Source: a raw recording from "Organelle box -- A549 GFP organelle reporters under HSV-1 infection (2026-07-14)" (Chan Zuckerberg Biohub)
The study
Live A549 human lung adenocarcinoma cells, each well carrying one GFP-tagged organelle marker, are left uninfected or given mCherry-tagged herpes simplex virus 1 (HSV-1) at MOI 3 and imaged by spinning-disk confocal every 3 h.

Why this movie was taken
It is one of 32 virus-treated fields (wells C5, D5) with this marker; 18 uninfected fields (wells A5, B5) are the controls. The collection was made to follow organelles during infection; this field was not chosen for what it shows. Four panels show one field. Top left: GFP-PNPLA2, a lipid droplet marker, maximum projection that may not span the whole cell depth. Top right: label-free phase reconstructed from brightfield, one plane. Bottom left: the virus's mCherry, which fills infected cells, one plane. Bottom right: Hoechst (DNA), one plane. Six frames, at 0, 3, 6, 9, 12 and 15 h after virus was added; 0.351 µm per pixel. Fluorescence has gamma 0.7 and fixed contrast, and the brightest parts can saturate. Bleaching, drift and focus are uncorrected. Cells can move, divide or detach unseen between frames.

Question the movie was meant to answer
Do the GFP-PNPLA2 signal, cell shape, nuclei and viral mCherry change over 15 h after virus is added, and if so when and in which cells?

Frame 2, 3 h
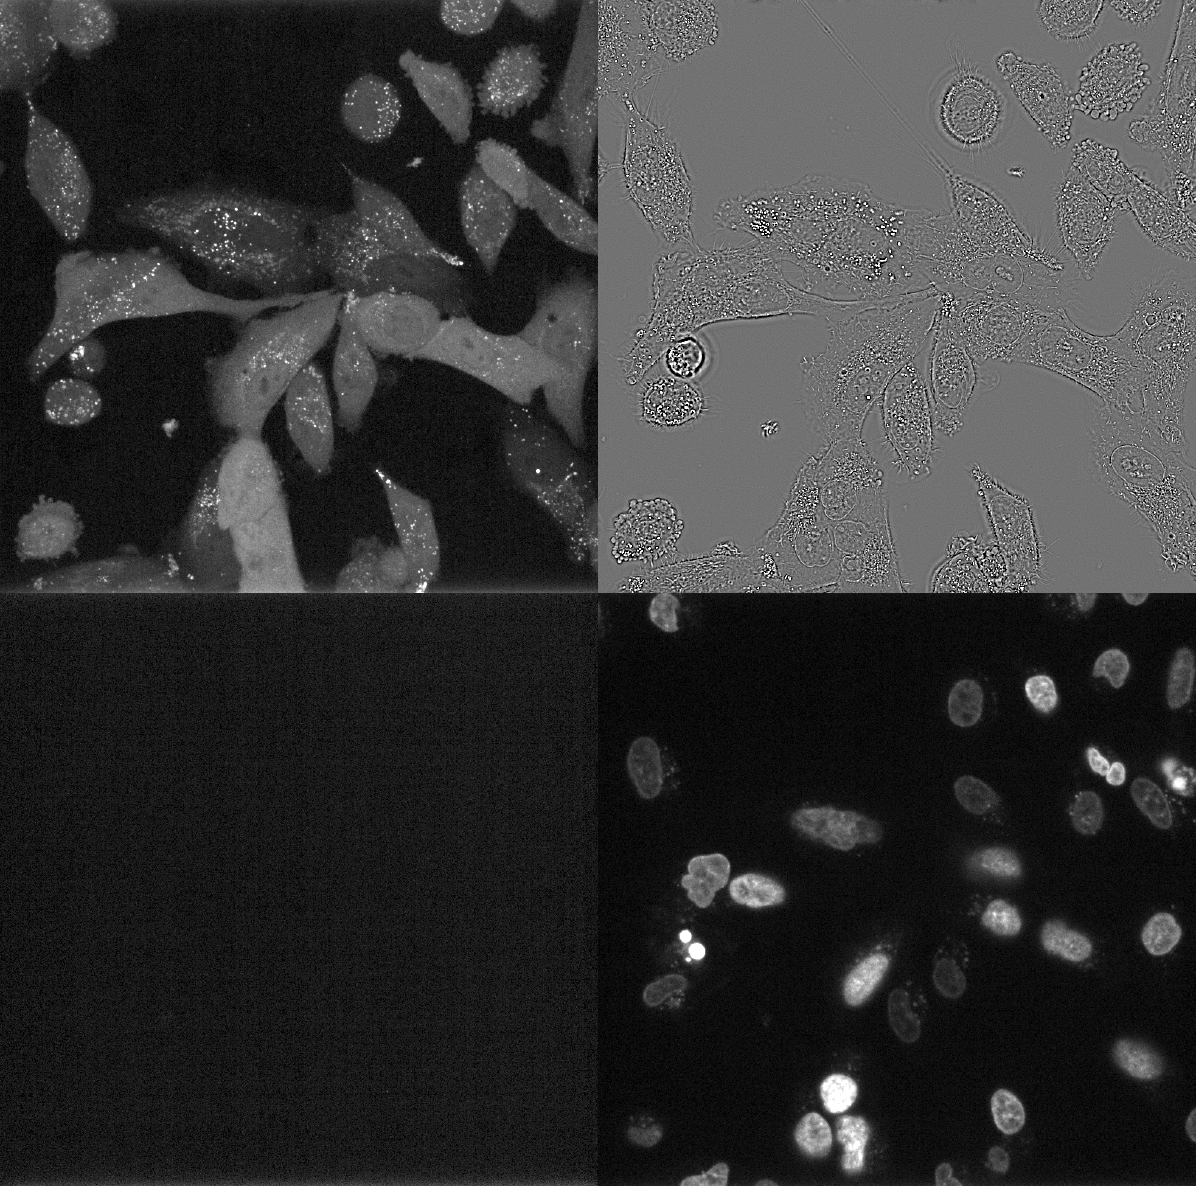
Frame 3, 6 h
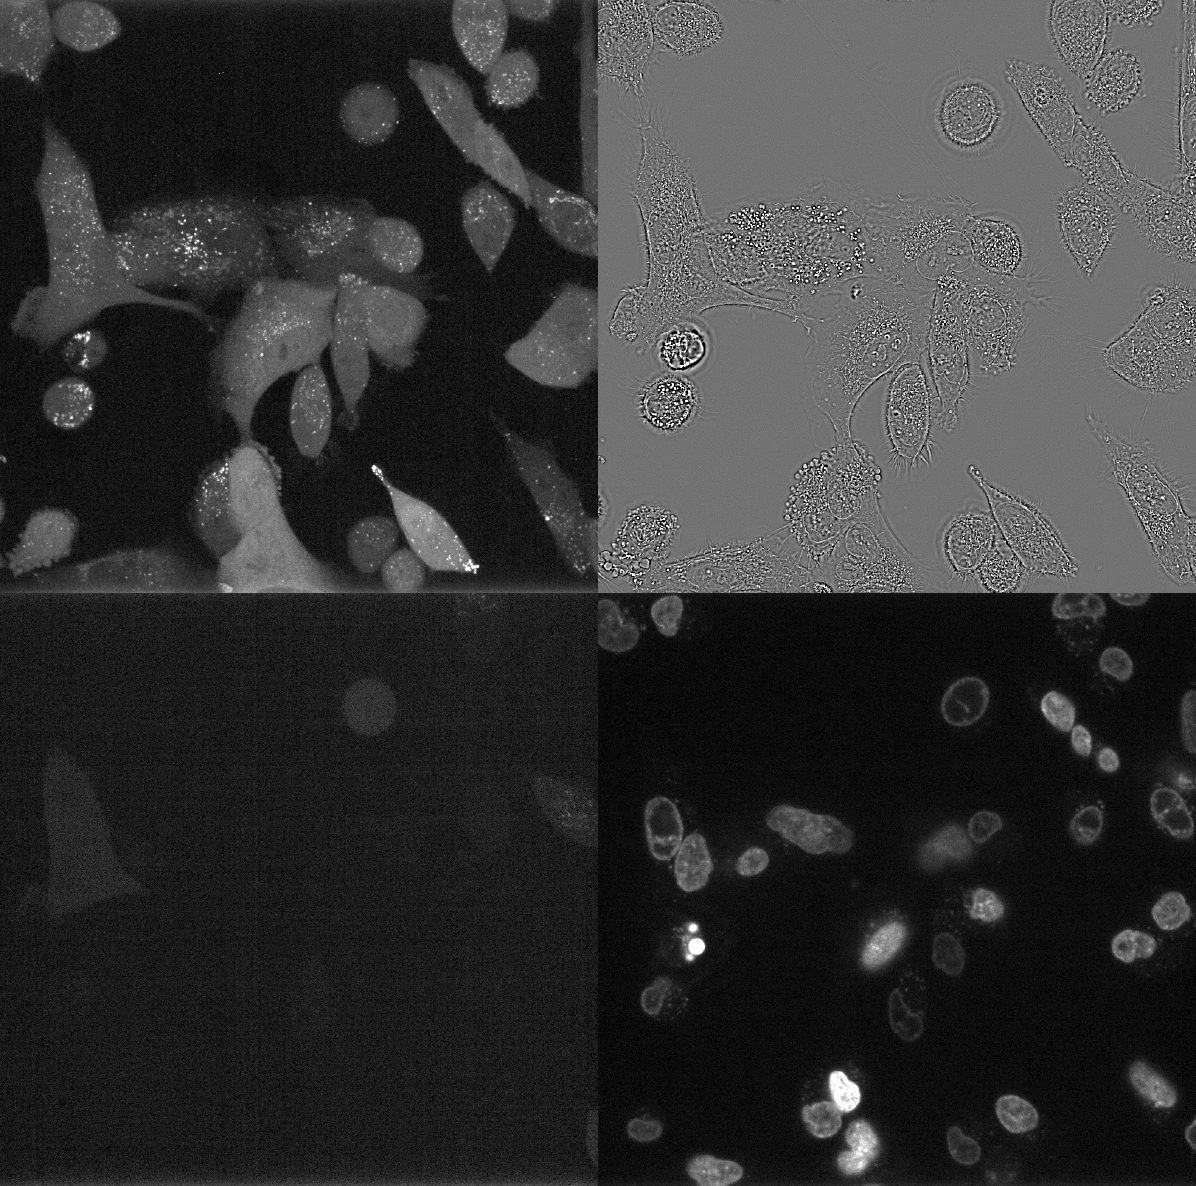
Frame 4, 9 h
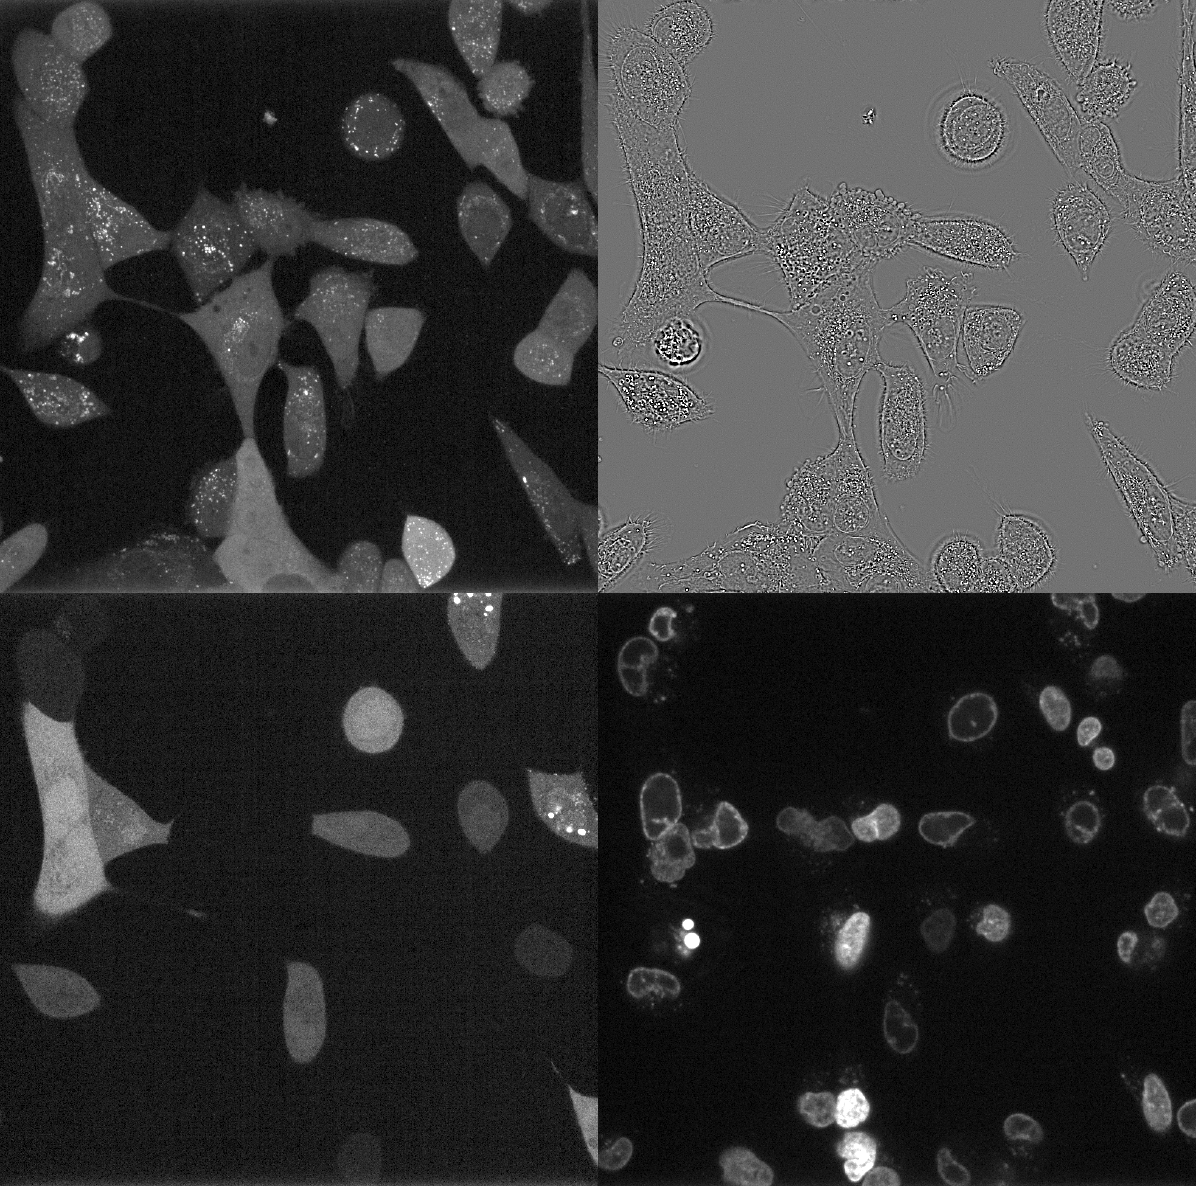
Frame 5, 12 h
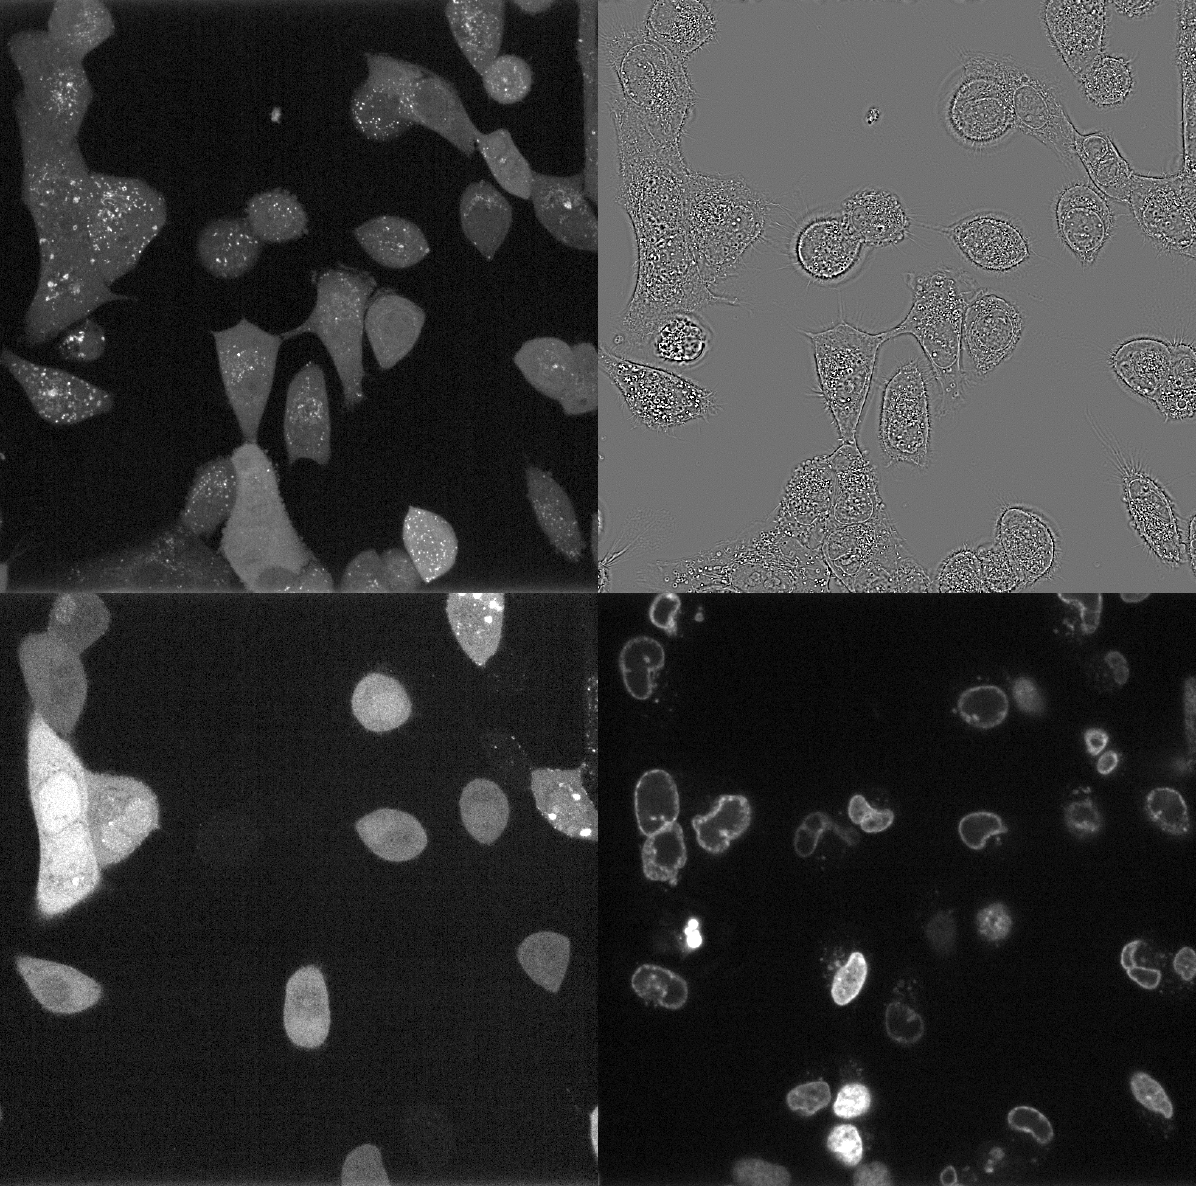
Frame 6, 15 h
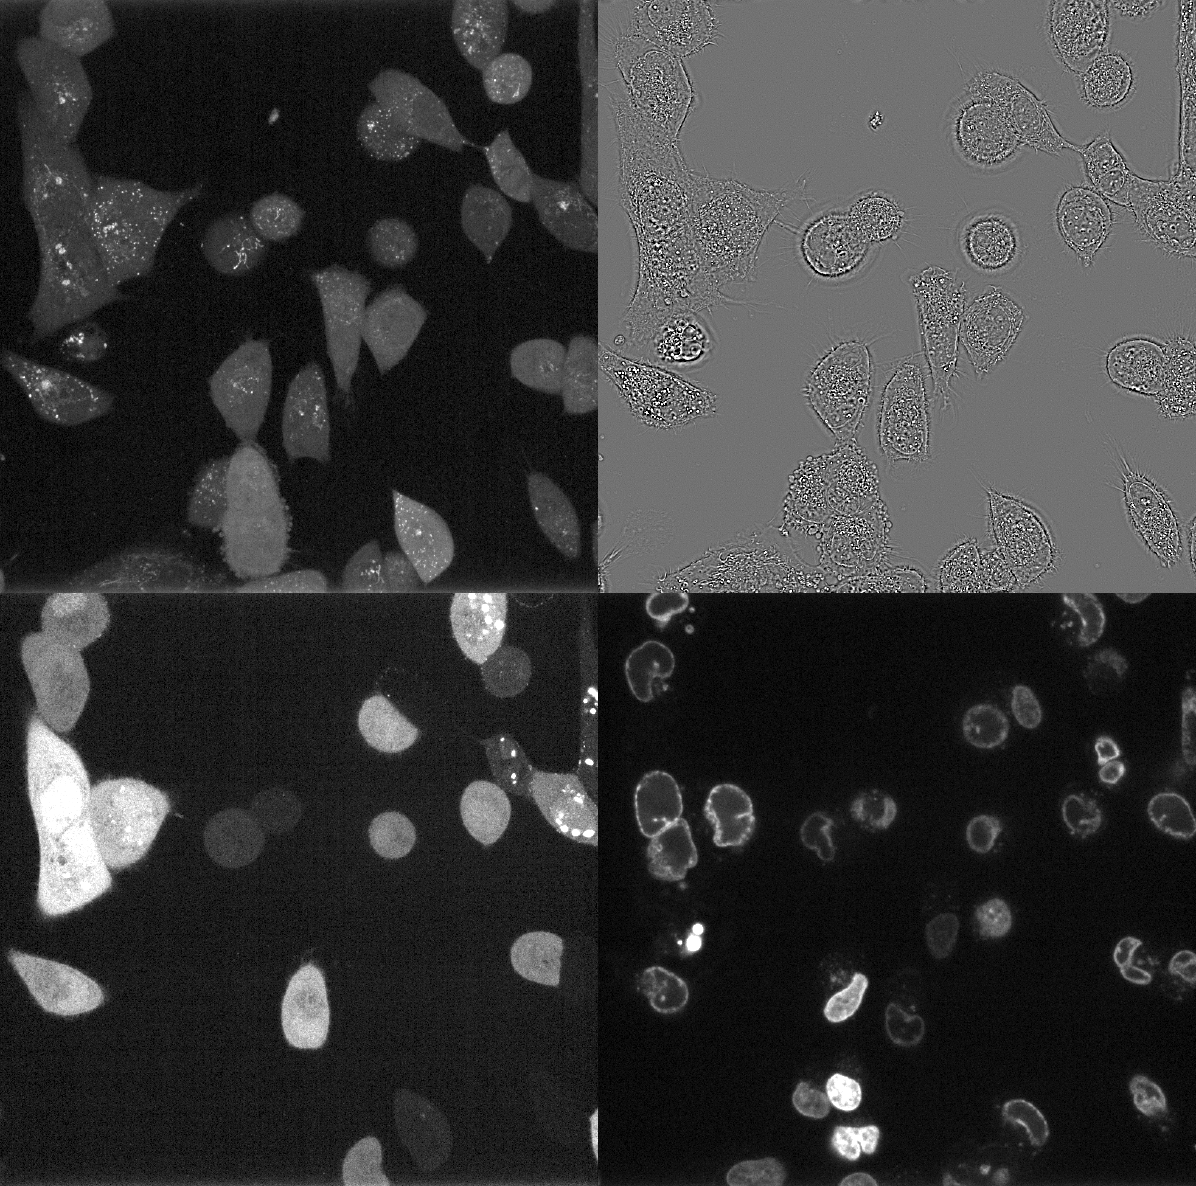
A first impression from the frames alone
Cells gain mCherry as dots first, with little diffuse signal, next to strongly positive cells. Seen: at 12 h small bright dots appear on only a faint diffuse signal, and at 15 h the dots are larger and brighter. Elsewhere, new positives start as an even faint fill. Inference: two routes may exist, viral expression (diffuse first) and uptake of mCherry-containing debris, vesicles or cell fragments from neighbours (dots first). If so, mCherry thresholding would overcount infected cells late in infection.

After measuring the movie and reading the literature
Red-dotted cells look infected, not just debris-fed
A few cells do show the virus's red label as dots before they fill with red, but in the 10 such cells measured 97 of 112 bright dot sightings lay inside the nucleus, and the cell first noticed already had infected-looking nuclei, so it was probably infected itself, although some of its first dots, near its edge, remain unexplained.

What could not be tested comes first. Deciding between uptake and viral expression for single dots needs a depth stack, a lysosome or capsid marker, or a co-culture with replication blocked. None is available. One available test also came out flat: at 12 h, the first frame with mCherry, only 4 of 7 bright dots in the two reported cells were nuclear, against 3.8 expected from area.

The observation itself is real. The narrow cell has no mCherry at 9 h, four bright dots on a faint level at 12 h, and larger, brighter dots at 15 h. Two uninfected movies have no such dots in 14 frames, and all three other infected movies have dotted cells.

The proposed meaning, that such cells may be uninfected and merely hold debris, is not supported. Both nuclei of the narrow cell turn hollow, from 0.99 and 0.97 (centre over ring) at 6 h to 0.59 and 0.70 at 12 h; one is already 0.79 at 9 h, before any mCherry. Hollow nuclei were found in 82% of 61 mCherry-positive nuclei at 12 h but 10% of 67 control nuclei. Nearly half of mCherry-negative nuclei in the infected wells were hollow too (45% of 49), which fits infection ahead of the label but also means hollowing is not a proof for one cell.

Across 10 dotted cells chosen by eye, 97 of 112 bright dots were nuclear, 62 expected; in the two reported cells at 15 h it was 8 of 9, 3.9 expected. Less selective counts gave weaker enrichment. Two cells were dotted at 6 h, when every other visible positive region was dimmer than they were, though both touch the frame edge. The simplest account is viral nuclear foci that grow. Whether they are replication compartments, capsid-protein aggregates or something else is inference. Both are known in HSV-1: PMC3432071 is the nearest paper opened, with PMC8123221 for growth of compartments.

Some of the idea survives. Three of the seven onset dots lie outside nuclei, and fine dots rim two mCherry-negative cells at 15 h. These could be surface particles, blebs or taken-up material. A proximity test leaned towards bright neighbours (P = 0.07, five nuclei) but was biased that way.

Imaging limits: mCherry and Hoechst are single planes, so projection did not create the overlap, but dots above or below a nucleus within the optical section could look nuclear. Only GFP is projected. Gamma and saturation exaggerate and clip dot brightness, and 3 h gaps hide whether a short even phase came first. So thresholding is not shown to overcount infected cells here; nothing wider than these ten cells is claimed.

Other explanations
1. Uptake of mCherry debris as the main source of dots in these 10 cells: about 8%. For: the narrow cell touches a bright cell; 2 of its 4 first dots are at the margin; the 5 late weak dotted nuclei had distances 66, 1, 10, 0, 1 px to bright signal against a median of 26 px for 48 diffuse ones (P = 0.07). That distance is biased short because a cell's own bright dots count as bright signal. Against: nuclear position, hollow nuclei, two dotted cells at 6 h.
2. Surface particles, blebs or uptake as an additional source, including the marginal dots at 12 h: about 55%. For: 3 of 7 onset dots are outside nuclei; fine dots rim two mCherry-negative cells at 15 h. Origin untested.
3. Lysosomal or autophagic mCherry within infected cells as main source: about 10%. No lysosome marker; nuclear position argues against it.
4. Noise, autofluorescence or GFP bleed-through: under 2%; no dots in uninfected movies, red and green dots largely separate.

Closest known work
Nearest opened: PMC3432071 (passages): HSV-1 with fluorescent VP26 forms nuclear aggregates depending on tag, cell type and stage. Same: nuclear foci of a viral fluorescent label. Differs: label known, no A549 onset classes.
PMC8123221 (passages): live EYFP-ICP4 replication compartments become fewer and larger from 6 to 9 h. Same: fine foci then fewer large ones. Differs: label, Vero cells, 10 min sampling.
PMC4664988 (passages): review of nuclear capsid-protein aggregates ('assemblons').
PMC7948757 (passages): reporter HSV-1, staged localisation and variation between cells.
Not opened, leads only: PMC4256261, PMC4959669 (particle exocytosis).
Left as new: only that dotted and even onset coexist in one A549 field with this stock; I found no statement of that, after a limited search.

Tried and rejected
All less favourable measures: whole-field dots, 274 of 758 nuclear, 232 expected, dominated by speckle and edges of bright cells; weak-pixel dots, 20 of 60 nuclear, 12 expected, and in C5_7 0 of 7 nuclear; low-threshold dots in chosen cells, which include noise and give much weaker enrichment. The strong 97 of 112 comes from cells chosen by eye because they were dotted and from a brightness cut set after those attempts. One dotted D5_6 cell at 9 h was dropped because its nucleus failed to segment. The proximity test is underpowered and biased. Not run: z-stack position, lysosome or capsid label, replication block, co-culture; these need new data or the raw archive.

